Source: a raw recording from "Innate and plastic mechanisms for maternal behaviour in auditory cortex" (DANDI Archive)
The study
The authors image calcium in excitatory or inhibitory neurons of the auditory cortex of female mice while playing pure tones, pup distress calls, or calls morphed to be faster or slower. They ask how much of the cortex's sensitivity to pup calls is innate, and how experience with pups and oxytocin shape it.

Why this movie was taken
It is one of many recordings made to compare females with different pup experience, and was not chosen for what it shows, so it may be uneventful. Mouse EV86 (C57BL/6) is a virgin co-housed with a mother and litter. Two-photon imaging in vivo of the right auditory cortex, one grey panel; a calcium indicator (type not recorded) in excitatory neurons brightens as calcium rises with firing. Prototypical calls (the most common interval between syllables) were played; the session name appears to list three, 71b, j6a and 61f. Sound times are not stored, so brightening cannot be tied to a call. The clip covers 59.14 s (232 frames, about 0.26 s apart) from raw frames 129-362 of 1220. A 3-frame running mean (0.8 s) and slight smoothing blur fast changes; contrast is fixed. Motion and bleaching are uncorrected, so shifts in the image can mimic signals. Scale unknown; the view may be rotated or mirrored.

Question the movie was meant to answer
Do excitatory neurons in the auditory cortex of a pup-experienced virgin change in brightness while prototypical pup calls are played, and if so, which cells and when?

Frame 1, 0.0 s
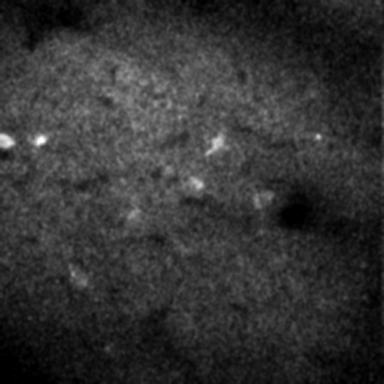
Excitatory neurons of the auditory cortex, mostly pyramidal cells, sit here in a dense mesh of their own dendrites and axons. When such a cell fires, voltage-gated channels admit calcium, which the indicator binds and reports as brightness; pumps and buffers then clear it, typically over about a second. Pup calls reach these cells through the auditory thalamus and local circuits, where inhibition helps restrict which neurons fire. In other work, co-housing with a mother and litter, with oxytocin, reshapes this balance; the recording asks whether prototypical calls recruit these cells.

At this moment most of the population looks quiet or only weakly labelled: diffuse neuropil signal dominates and only about half a dozen cell bodies stand out. One, beside the large dark gap, is a faint ring, as expected when indicator fills cytoplasm but not the nucleus. That gap and the thinner dark streaks are probably blood vessels, which carry no indicator and shade tissue beneath them. Two compact bodies near one edge are far brighter. They may be firing, but heavy expression or a calcium-loaded, unhealthy cell would look the same; only rises and falls over time can separate these.

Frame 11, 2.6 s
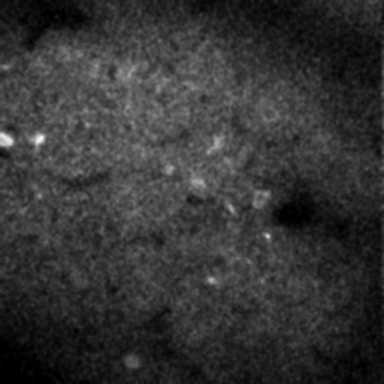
The brain probably moves briefly here, bringing different small elements into focus, although sparse firing may add to what lights up. Around 2 to 3 s the tissue slips sideways and its fine texture departs from its usual pattern, including the dark vessel profile beside the central cells; calcium cannot move a vessel. From about 1.8 s, a short streak and a spot near the ring-shaped neuron brighten with a third spot farther away. They look too small for cell bodies and are probably pieces of dendrite or axon. A rounder body, probably a soma, emerges near the field's margin from 2.0 s and is clearer at 2.6 s.

Meanwhile, a soma on the opposite side and a separate bright point fade, and the irregular central cell dims, recovers near 2 s and dims again. The inner of the two bright edge bodies also loses about a third of its signal by about 2 s, while the outer one holds. The dimming cells fit a short excursion from the plane, so this interval gives weak evidence about firing. The new soma remains a candidate transient if it decays in place.

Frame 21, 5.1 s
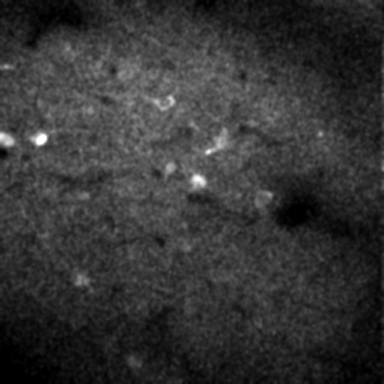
The imaged plane settles after its brief excursion, and then one pyramidal neuron probably begins to fire. The small neurite-like pieces beside and beyond the ring-shaped neuron are gone by about 3.3 s as the surrounding texture returns. The irregular central cell regains a sharp, bright process by 3.8 s, probably a dendrite. The soma below it brightens from 3.3 s, the inner edge body from about 4 s and a small soma between them from about 4.6 s. Returning focus probably explains part of these rises, but their staggered timing leaves room for calcium.

The clearest event comes between 4.6 and 5.1 s, when a new neuron appears as a crisp ring with a process. It climbs out of the neuropil within about half a second while vessels and fine texture hold steady, so calcium entering during a burst is the better reading; the ring shape itself only shows that its nucleus lacks indicator. The soma near the margin stays bright to about 4.4 s and then begins to fall in place, a slow decay that could be calcium clearance.

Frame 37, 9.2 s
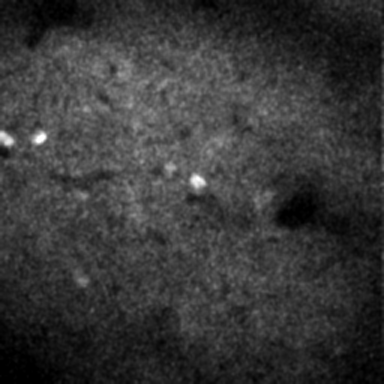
The ring-shaped neuron that has just fired now clears its calcium, losing half its added signal in about 1.3 s from a peak near 5.6 s and reaching neuropil level by about 8.4 to 9.2 s. It fades in place and keeps its outline while it is bright enough to read; the broken arc at 7.2 to 7.9 s is what a dim ring looks like through photon noise, so the tissue need not have slipped. Vessels and texture around it stay much the same. A short neurite-like piece beside it brightens at 7.4 to 8.4 s, after the soma has faded, so it may belong to another cell.

The central cell and its dendrite hold until about 8 s and then fade almost into the neuropil by 9.2 s, probably with falling calcium. The soma below it keeps brightening in steps, with no complete decay. The ring beside the large vessel and the soma opposite dim too, but modestly. The two brightest bodies persist, although they reach the display limit at times, so changes within them may be hidden.

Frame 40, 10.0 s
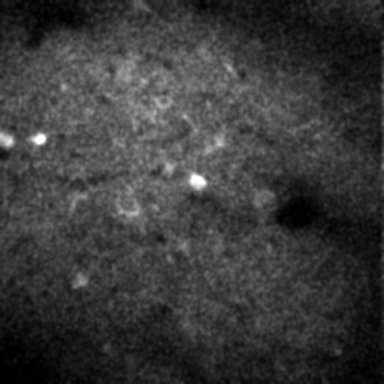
A signal shared across much of the tissue rises here: the diffuse neuropil, which pools many fine dendrites and axons, climbs by roughly a tenth over about 2 s and peaks near 10.0 s. The dark lumen of the large vessel does not brighten with it, so stray light is unlikely, and the rise is uneven, strongest in the middle and weak toward the edges. This could be a weak population response in many neurites at once; a change of depth could contribute and cannot be excluded.

Individual neurons join in. By 9.5 s a thin process and part of a ring emerge below the long dark vessel, and the ring is clearer at 9.7 to 10.0 s around an unlabelled nucleus. The smaller ring that appears at 10.0 s lies where the neuron seen at 5.1 s was, so that cell is probably firing again. The central cell also returns, with its dendrite sharpest at 9.7 s, and short streaks, probably dendrites or axons, light up far apart. The soma below the central cell stays bright. Without sound times, none of this can be tied to a call.

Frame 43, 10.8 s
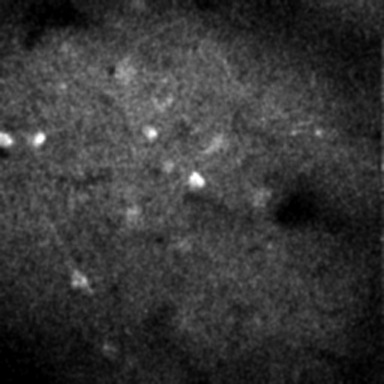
A compact neuron above the long vessel, near the central cell, probably fires here: it rises from neuropil level at 10.0 s to strong brightness by 10.8 s without changing place. A rise of under a second suits calcium entry during a burst. The tissue also shifts slightly in these frames and its texture departs from the usual pattern between 10.2 and 10.8 s, so refocusing cannot be dismissed until the cell is seen to decay.

Other cells change on their own schedules. The small ring that returned at 10.0 s, the neuron active at 5.1 s, peaks near 10.2 to 10.5 s and weakens by 10.8 s, a smaller event than its first. The larger ring below the long vessel breaks up and becomes a small filled patch, which fits a slightly changed section as well as falling calcium. The distant soma brightens steadily as a thin process, probably a dendrite, comes into view beside it. The neuropil falls back from its peak at the same time, so the shared rise near 10.0 s was brief. The persistent soma below the central cell shows no clear transient.

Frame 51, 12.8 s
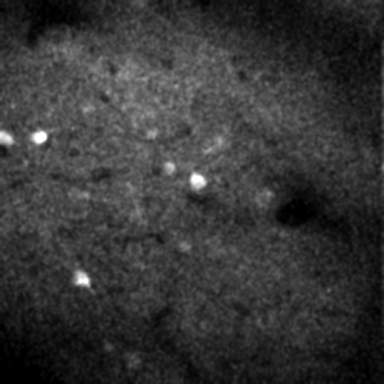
The compact neuron above the long vessel now clears its calcium: its signal peaks near 11.3 s, loses half its added brightness in about 1 s and is down to roughly a third by 12.8 s. It dims smoothly in place while the vessels and texture around it are back to normal, the decay that was missing when it first lit up. Together the fast rise and slower fall make a burst of firing the best explanation for this cell.

The distant soma follows a different course, brightening steadily and becoming more compact through 12.8 s, a rise over several seconds that suggests sustained firing, with its dendrite fading meanwhile. The small soma beside the persistent one also strengthens. One of the two brightest bodies, the inner one, brightens modestly, and the neuron beside the large vessel shows its clearest ring near 12.0 s without much change in total signal. The neurite-like streaks beyond the large vessel are gone by 11.5 s. The cells are therefore active at staggered times rather than in one burst.

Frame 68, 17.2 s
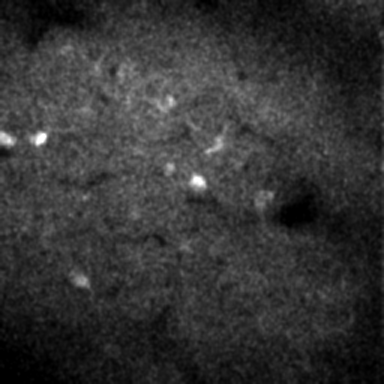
The distant soma probably ends a spell of sustained firing here: it peaks near 13 s and loses about half its brightness by 17.2 s, with a small rebound near 16 s. The fall is slower than a single transient, as if calcium were still entering while pumps cleared it. The surrounding texture stays steady, so loss of focus is a weaker explanation. The former candidate above the long vessel finishes its decay by about 13.8 s without another rise. The persistent soma and the two brightest bodies stay bright.

At 13.3 to 13.6 s two small neurite-like pieces and a broader patch flash up far apart and are gone by 14.3 s. The diffuse neuropil rises by about 5 per cent at the same moment while vessel profiles hold, so this may be a brief shared dendritic or axonal signal, though a short movement could add to it.

The central cell dims by 14.3 s, then regains a sharp, branched dendrite by 16.4 to 17.2 s. From 16.4 s an irregular cell with fine processes brightens above it, where the ring-shaped neuron was active near 5 s and 10 s, so that neuron is probably starting a third event.

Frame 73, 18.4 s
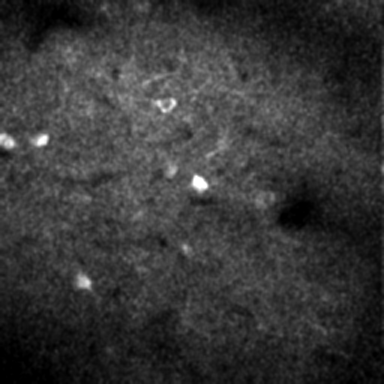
The neuron above the central cell fires again, now in its strongest event: its signal climbs for about a second, peaks near 17.7 s and has begun to fall by 18.4 s. It is the same cell that appeared as a ring at 5.1 s and more weakly at 10 s, with the same rim around an unlabelled nucleus and the same process leaving one corner, a shape that fits a pyramidal cell body. A cell that returns at one place with one outline, between spells when it is lost in the neuropil, is best explained by repeated calcium entry, because the vessels and fine texture around it are at their steadiest here. The patch seemed to become a closed ring simply because the dim rim had been too noisy to read.

A thin neurite appears above this cell by 18.2 s, and the diffuse neuropil begins to rise, so weak activity may be spreading in the surrounding processes. The central cell and its dendrite fade meanwhile. The persistent soma brightens, and the distant soma regains signal from 17.9 s, two further candidates for firing at about the same time.

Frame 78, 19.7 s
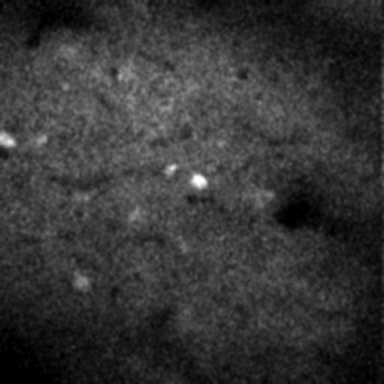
Several active neurons lose calcium signal together here, just as a shared neuropil rise peaks and fades. The triangular pyramidal neuron falls from 18.4 s, with a small rebound at 18.9 s, and is almost lost in the neuropil at 19.7 s; it dims in place, and its rim opens into a cup only as it approaches the noise. The inner of the two brightest bodies, which had stayed high for most of the movie, drops steadily from 18.7 s and loses most of its signal by 19.7 s while its neighbour at the edge stays bright. The distant soma dims too, and the central cell nearly disappears.

The texture and vessels change little over this second, so the simplest explanation is that a period of firing has ended and pumps are clearing calcium, rather than that the section has slipped. A small movement could still add to it. The diffuse neuropil peaks near 18.8 s, roughly a tenth above its level at 18 s, and falls by 19.7 s without any change inside the large vessel, so many fine processes may have been briefly active. The persistent soma stays bright and the small soma beside it brightens.

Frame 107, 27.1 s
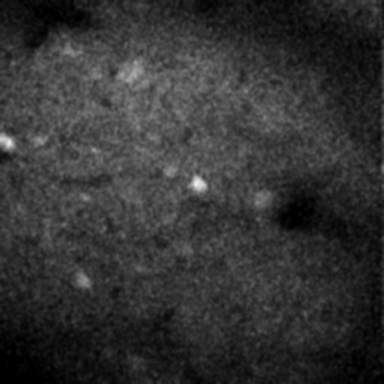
A second, different neuron becomes active above the long vessel, nearer the inner edge body than the compact cell that flashed at 10 to 13 s. It rises from neuropil level at 20.0 s to a peak near 21.2 s, falls by about half by 22.8 s, rises again to a second peak near 25.3 s and is weak by 27.1 s. It stays in place as a bright point beside a dimmer patch, probably a bright process next to its soma, and looks like a streak or point only when the patch is dim. Two rises of about a second, each followed by decay while the vessels hold, fit two bouts of calcium entry better than refocusing.

Other cells have gone quiet: the central cell is lost in the neuropil by about 21 s, and the inner edge body stays faint. The small soma beside the persistent one rises and falls on its own schedule. Near 27.1 s, however, the persistent soma and this neighbour dim and soften together while the tissue texture departs from its usual pattern, so that dip is probably defocus. A broad patch near a small vessel strengthens from 25.9 s.

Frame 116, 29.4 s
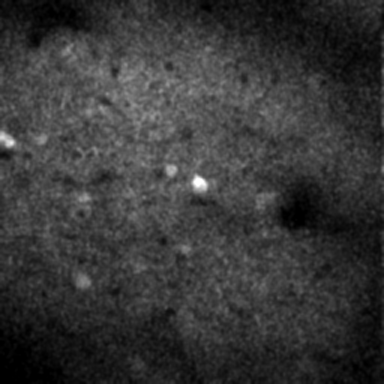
The persistent soma and its small neighbour recover together after their shared softening, which fits a return to focus better than a burst. The persistent soma brightens from 27.6 s, is strongest around 28.2 to 28.7 s and stays bright without a clear decay. Its neighbour passes from a faint blur to a compact, rounder body by 29.4 s. The surrounding texture returns to its usual pattern over the same second, so added calcium is not needed to explain these two rises.

Other cells fade meanwhile. The broad patch near the small vessel narrows to a slanted streak by 28.2 s and is lost in the neuropil by 28.7 s. The neuron beside the large vessel dims modestly. The two-part cell above the long vessel, active until about 26 s, is only a flickering point at 27.6 s and then disappears. The inner edge body partly regains signal near 28.7 s, then weakens; that small rise comes after the plane has settled, so it could be a weak calcium event. From 29.2 s the diffuse neuropil brightens by several per cent across the field, a possible weak shared signal.

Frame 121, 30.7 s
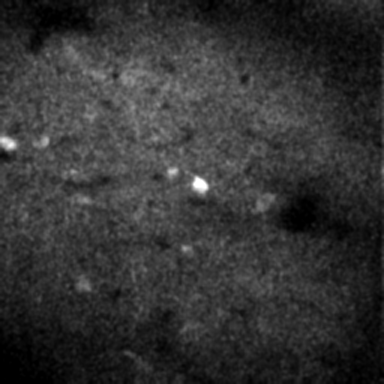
The diffuse neuropil peaks near 29.6 s, several per cent above the seconds around it, and falls by about 30.5 s while the lumen of the large vessel does not brighten. Many fine processes may have been weakly active together, though no group of somata fires with them and a change of depth could contribute.

The inner edge body fades to a faint slanted patch by 30.2 s and then regains part of its signal, appearing as a cup and finally a crescent around a dimmer centre. That centre may be an unlabelled nucleus; if so, it weakens my early suggestion that this was an unhealthy, indicator-filled cell. The tissue slips sideways over the same second, so movement probably contributes, and added calcium remains possible. A thin neurite emerges near the field's margin from 30.5 s. The persistent soma stays bright while its small neighbour shrinks to an angular spot, and the neuron beside the large vessel becomes better defined without gaining much signal.

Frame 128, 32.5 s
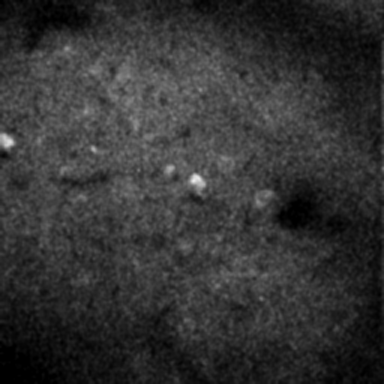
The persistent soma loses signal again, as it did near 27 s, and the optical section is probably changing level again, so this is weak evidence for calcium being cleared. The soma is still bright at 31.2 s, then dims from 31.7 s and becomes smaller and irregular by 32.3 s, as its small neighbour dims with it and the tissue texture departs from its usual pattern. Over the same period the inner edge body fades out by 31.7 s, and two dimmer somata below the long vessel follow into the neuropil. A shared drop in firing could dim several cells, but movement explains them and the changed texture together.

A small cell or dendrite on the long vessel's border brightens at 31.0 to 31.2 s with a fine process crossing the vessel, then fades by 31.7 s, and a faint soma appears between the persistent and central cells from about 31 s. These are brief enough for calcium, yet the tissue is shifting at the same time. A separate point sharpens above the vessel from 32.0 s, where the two-part cell was active near 21 and 25 s; it may be the same process briefly in view.

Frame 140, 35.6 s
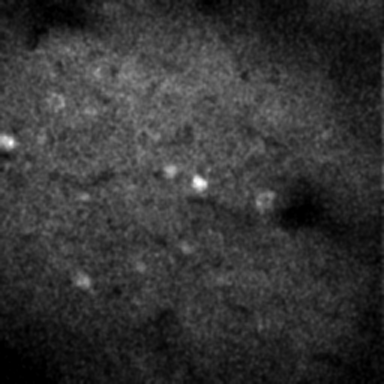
The neuron beside the large vessel probably fires here: its signal almost doubles within about 0.8 s, peaks near 34.6 s and falls back by 35.1 s. It stays in place as a rim around its unlabelled nucleus, brightest on one side at the peak, and keeps the same ring shape at its resting level by 35.6 s. The vessels and texture hold steady and the persistent soma shows no matching rise, so calcium entering and being pumped out is the best explanation. The fall is quick for a calcium indicator, which leaves a little doubt.

Other cells become active on different schedules. The distant soma returns from 33.5 s and is still rising at 35.6 s, a slow climb that could be sustained calcium. A new ring-shaped neuron emerges faintly at 34.1 s and clears by 35.6 s, probably a weak event in a second cell cut through its nucleus, while the inner edge body is faintly visible at 34.6 to 35.1 s. The persistent soma has recovered by 33.0 s, so its earlier dip was probably defocus. The neuropil stays flat, so these are isolated cells rather than a shared burst.

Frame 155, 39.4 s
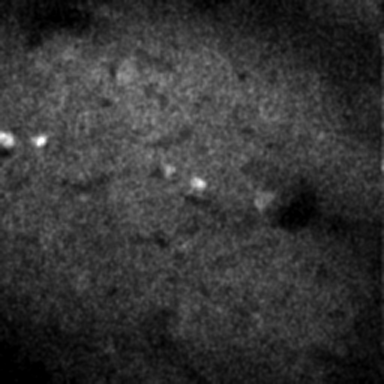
The inner edge body gives the sharpest rise of this interval, and it is probably firing. It is a faint patch through 37.4 s, almost merges with the neuropil at 38.1 s, then more than triples its signal within about a second, compact and very bright at 38.9 to 39.4 s. Calcium entering during a burst can rise that fast, and the vessels and fine texture show no clear change as it does so. The persistent soma and its small neighbour do dim together from 38.1 s, as they did when the tissue moved earlier, so a small shift in depth is not excluded; decay in place would strengthen the case for calcium.

The broad patch near the small vessel, probably a large soma, also re-emerges from 38.1 s, while the distant soma falls from its peak near 36 s to a faint trace, as if its calcium were clearing. The neuron beside the large vessel brightens only slightly as a more filled, angular body. The new ring-shaped neuron comes and goes faintly in one place. These opposing changes show no shared burst.

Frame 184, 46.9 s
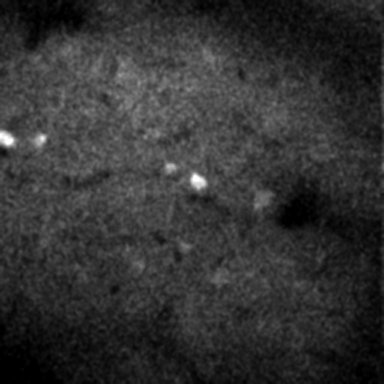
The inner edge body holds its high signal for about 4 s and then loses it, the course expected if sustained firing loaded it with calcium that pumps then cleared. It is bright from 40.7 to 42.8 s, clearly dimmer by 43.3 s, faint at 45.6 s and partly recovered by 46.9 s. It fades in place while vessels and texture hold, the decay that was missing before.

As it fades, the outer edge body fires: its signal jumps by about half at 44.0 s, within a frame or two, peaks near 44.5 s and is still raised at 46.9 s. The dark vessel beside it does not change, and it does not move toward its neighbour, so an abrupt calcium rise with slow clearance fits far better than the section sliding between the two cells. Its brightness reaches the display limit, so the real jump is probably larger. This cell had looked constant until now, so its brightness is not simply a fixed, unresponsive label.

A soma below the persistent one brightens to a peak near 42.8 s and fades by 45 s. A short process lies beside the inner body near 40.7 s, with brief neurite points elsewhere. These are separate, staggered events.

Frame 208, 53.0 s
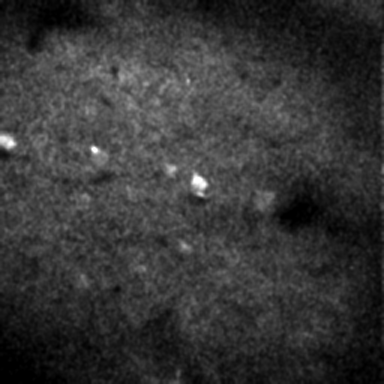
Three neurons brighten within about a second of 48 s, probably because each fires. The inner edge body rises to a second peak at 47.9 s, is smaller and dimmer at 48.9 s and nearly gone by 49.9 s, a decay in place that fits calcium clearance. The two-part cell above the long vessel shows a small, brief rise at about the same time. A ring-shaped neuron above the inner body, the one faintly visible near 35 s, then appears from 48.4 s, peaks at 48.9 s and fades by 49.9 s, and returns at the same place with nearly the same outline at 50.4 to 51.2 s. Vessels and texture are steady throughout, so two calcium events in this cell fit better than back-and-forth movement. Three cells close in time could be a sparse shared response, or chance.

The two-part cell strengthens again from 52.0 s to a bright point beside a dim patch, the same pairing as at 21.0 s, so it is probably firing once more; it is not the compact cell that flashed at 10 to 13 s. The persistent soma gains a separate crescent beneath it from 52.0 s, probably another part of the cell or a neighbour.

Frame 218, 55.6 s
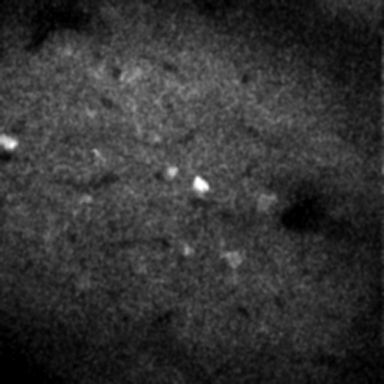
The two-part cell above the long vessel reaches its strongest signal here and then clears it: its point and patch stay bright from 53.0 s, join into a larger wedge that peaks near 54.0 s, lose half the added signal in about 1 s and leave only a faint slanted streak by 55.6 s. Vessels and texture hold steady, so this is best read as sustained firing followed by calcium removal. The streak is probably the bright process, which outlasts the dimmer soma patch above the noise, so the change of outline does not need a new section.

Other cells rise near the same time. The persistent soma brightens between 52.5 and 54 s and loses its separate crescent, a soma below it peaks near 54.3 s, the distant soma briefly returns, and the diffuse neuropil is a few per cent higher from 53.0 to 54.2 s. This loose grouping could be a weak shared response, but the cells do not start or stop together. An irregular soma with a short process emerges lower in the field from 54.8 s and is strongest near 55.6 s, as the others fade, and is probably a further independent event.

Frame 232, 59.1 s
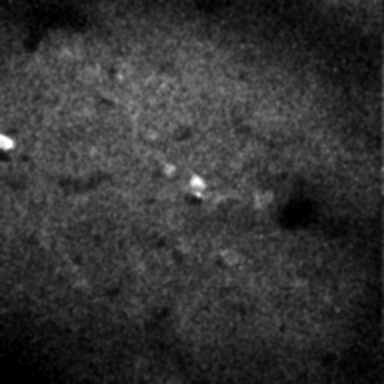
The persistent soma dips and recovers over about 3 s, most likely because the tissue moves out of its plane and back; a fall and renewed rise in calcium is possible but fits less well. It dims and softens from 56.8 s, is weakest at 57.9 s together with its small neighbour, and regains signal by 58.6 to 59.1 s. The tissue texture departs from its usual pattern over the same seconds and the whole neuropil dims slightly, which supports movement. The crescent seen beneath the soma near 53 s returns at the same time as the recovery, now joined by a thin process curving toward the neuron beside the large vessel. That makes the crescent probably part of a dendrite or axon, though whether it belongs to this soma is unclear. The irregular soma lower in the field is nearly lost by 57.3 s and faintly back by 58.6 s. The outer edge body instead brightens by about a third from 57 s, a possible calcium rise that the movement makes hard to judge.

A long, faint neurite also emerges at 59.1 s, reaching toward the small neighbour. The clip ends with several cells having shown calcium-like events, but none that can be tied to a call.

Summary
Sound reaches auditory cortex excitatory neurons through the thalamus and local circuits. When they fire, calcium enters, the indicator brightens, and pumps then clear the calcium. Here most cells stay close to the neuropil signal while about ten change on their own schedules. A triangular pyramidal neuron rises three times at one place with one outline (peaks near 5.6, 10.3 and 17.7 s), halving in about 1.3 to 1.5 s. A compact cell above the long vessel peaks at 11.3 s, and a different, two-part cell near it at 21, 25 and 54 s. The neuron beside the large vessel flashes at 34.6 s, another ring-shaped neuron at 48.9 and 50.9 s, and the outer edge body jumps at 44.0 s. The inner edge body is high until about 19 s, again from 38.9 to 43 s and at 47.9 s. The central cell is lost by about 21 s.

The plane is mostly stable: vessels and fine texture are nearly the same through the minute. Movement is clearest near 2 to 3, 27, 32 and 58 s, and in the last three the persistent soma and its small neighbour dip together. The neuropil also rises by about 5 to 10 per cent near 10, 13, 19 and 29.6 s, unevenly and without the large vessel's lumen brightening, so weak shared activity is possible.

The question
Yes for brightness: individual excitatory neurons change, most convincingly the triangular neuron, the compact and two-part cells, the ring-shaped neuron at 49 to 51 s and the outer edge body, with fast rises, slower decays and steady surroundings. These are probably calcium events, but there is no calcium-insensitive marker to prove it. The neuron beside the large vessel and the inner edge body are good but less certain. Without sound times no event can be tied to a call, and such activity may be spontaneous. There is no burst shared by many somata; the neuropil rises may be weak population responses or partly changes of depth.

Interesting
1. A few neurons stay high for seconds, such as the inner edge body (38.9-43 s). In another recording of this mouse with the same vessels and cells in view, the inner body stays dim for most of the minute, while the compact cell and the ring-shaped neuron are bright for about ten seconds or more. The active set therefore differs between recordings, which suggests sparse, changing recruitment; whether the calls select it is unknown. Repeated calls with sound timestamps and silent trials would test this.

2. Some neurons show unlabelled nuclei, while the persistent soma and outer edge body look filled. Nucleus-filled indicator can go with poorer responsiveness [PMC9699699], but the outer body's abrupt rise at 44.0 s argues that it still responds; it may simply be cut off-centre. Both reach the display limit, which hides part of their changes. Depth stacks with a nuclear marker would decide.

3. The neuropil rises and the brief depth excursions need separating. Axial movements of a few micrometres change large somata relatively little but small processes much more [PMC7318612]. The source of the movement is a guess, perhaps locomotion, grooming or arousal, and if calls provoke it, it could mimic evoked signals. A second fluorophore, fast volume imaging and body video would test this.

